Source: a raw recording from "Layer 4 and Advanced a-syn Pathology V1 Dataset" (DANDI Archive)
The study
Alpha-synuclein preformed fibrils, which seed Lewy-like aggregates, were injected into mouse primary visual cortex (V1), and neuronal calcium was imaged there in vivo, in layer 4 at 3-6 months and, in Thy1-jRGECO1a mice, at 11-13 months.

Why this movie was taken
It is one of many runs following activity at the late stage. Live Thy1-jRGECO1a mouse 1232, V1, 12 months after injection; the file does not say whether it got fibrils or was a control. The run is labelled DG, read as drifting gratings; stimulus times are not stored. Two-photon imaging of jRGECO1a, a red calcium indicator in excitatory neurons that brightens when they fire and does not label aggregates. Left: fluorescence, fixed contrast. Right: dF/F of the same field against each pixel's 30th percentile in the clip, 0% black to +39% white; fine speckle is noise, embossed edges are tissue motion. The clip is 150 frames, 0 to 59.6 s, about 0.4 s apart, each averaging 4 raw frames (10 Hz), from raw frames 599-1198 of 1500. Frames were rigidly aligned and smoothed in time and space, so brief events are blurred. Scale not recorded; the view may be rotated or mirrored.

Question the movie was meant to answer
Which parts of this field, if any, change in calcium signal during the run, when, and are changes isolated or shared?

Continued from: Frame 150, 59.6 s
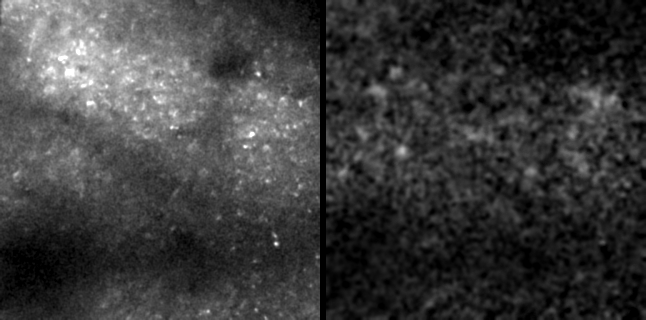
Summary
Excitatory neurons in this field work on two levels. Individual somata take up calcium in brief bursts, usually lasting one or two seconds; in Thy1-jRGECO1a cells the signal can fall by half in under 0.2 s (PMC6181368), so the longer ones probably reflect continued firing. The surrounding neuropil, probably reporting shared input, rises and falls over larger areas. Neuropil rises come at 2.8-4.0, 10.8, 18.8, 22.4, 26.8, 33.2, 37.6, 43.6, 51.2, 54.4 and 59.6 s, each with a changing set of somata; the most widespread before the clip's last frame is at 54.4-55.2 s. Lulls come about every 4 s until 25.6 s, then less regularly, at 31.2, 42.0, 46.4, 49.6 and 57.2-58.8 s. Field signal drops by up to about 10% while fixed puncta nearly keep their contrast, so reduced neuropil signal explains lulls better than dimmer illumination or defocus. A separate, evenly added lift, strongest in proportion in dim tissue, recurs every 4 s throughout; movement adds to it at 28.0 and 52.4 s.

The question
The movie answers this partly. Calcium signals change both in isolation and together. The clearest isolated changes are compact somata, such as the bright-neuropil neuron at 16.8 s and the lone soma at 49.2 s, both standing out against a low background. Shared changes are broad at 10.8, 26.8 and 54.4 s and favour tissue beyond the vessel-like gap at 18.8, 33.2, 37.6, 51.2 and 55.6 s. The even lifts at 4.0, 16.0, 28.0, 40.0 and 52.4 s are only partly neural. Weak display in the gap and shadowed tissue is not proof of a tissue source, because dim areas are damped. Without stimulus times, responses cannot be tied to gratings; without treatment or a control, they cannot be tied to alpha-synuclein.

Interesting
1. The even lift keeps a 4 s beat, also found in another run of this mouse and in one other mouse, but not in a third. It could be stimulus-screen light or stimulus-locked out-of-focus signal. The rhythm is clear, its source a guess. Grating times and a run with the screen on but the laser off would decide.

2. Neurons burst during lulls (16.8, 29.6, 49.2, 57.6 s), and several fire repeatedly, including the lone soma (47.6, 49.6, 53.6, 57.6 s). They may be differently tuned or weakly coupled to the population. I am fairly confident of the bursts, not of their cause. Full-rate traces with neuropil subtraction would test this.

3. Neuropil beyond the gap is repeatedly raised more than other tissue (18.8, 33.2-34.8, 37.6-38.4, 43.2, 51.2, 55.6 s). It could share a retinotopic location or input source. I am moderately confident of the pattern. Retinotopic mapping and axonal calcium imaging would help.

4. Many bright puncta persist without matching calcium rises. Indicator accumulates in lysosomes in these mouse lines (PMC6181368), though lipofuscin is possible at this age. Spectral imaging, indicator-negative littermates and lysosomal staining would distinguish these; phosphorylated alpha-synuclein staining would test any relation to pathology.

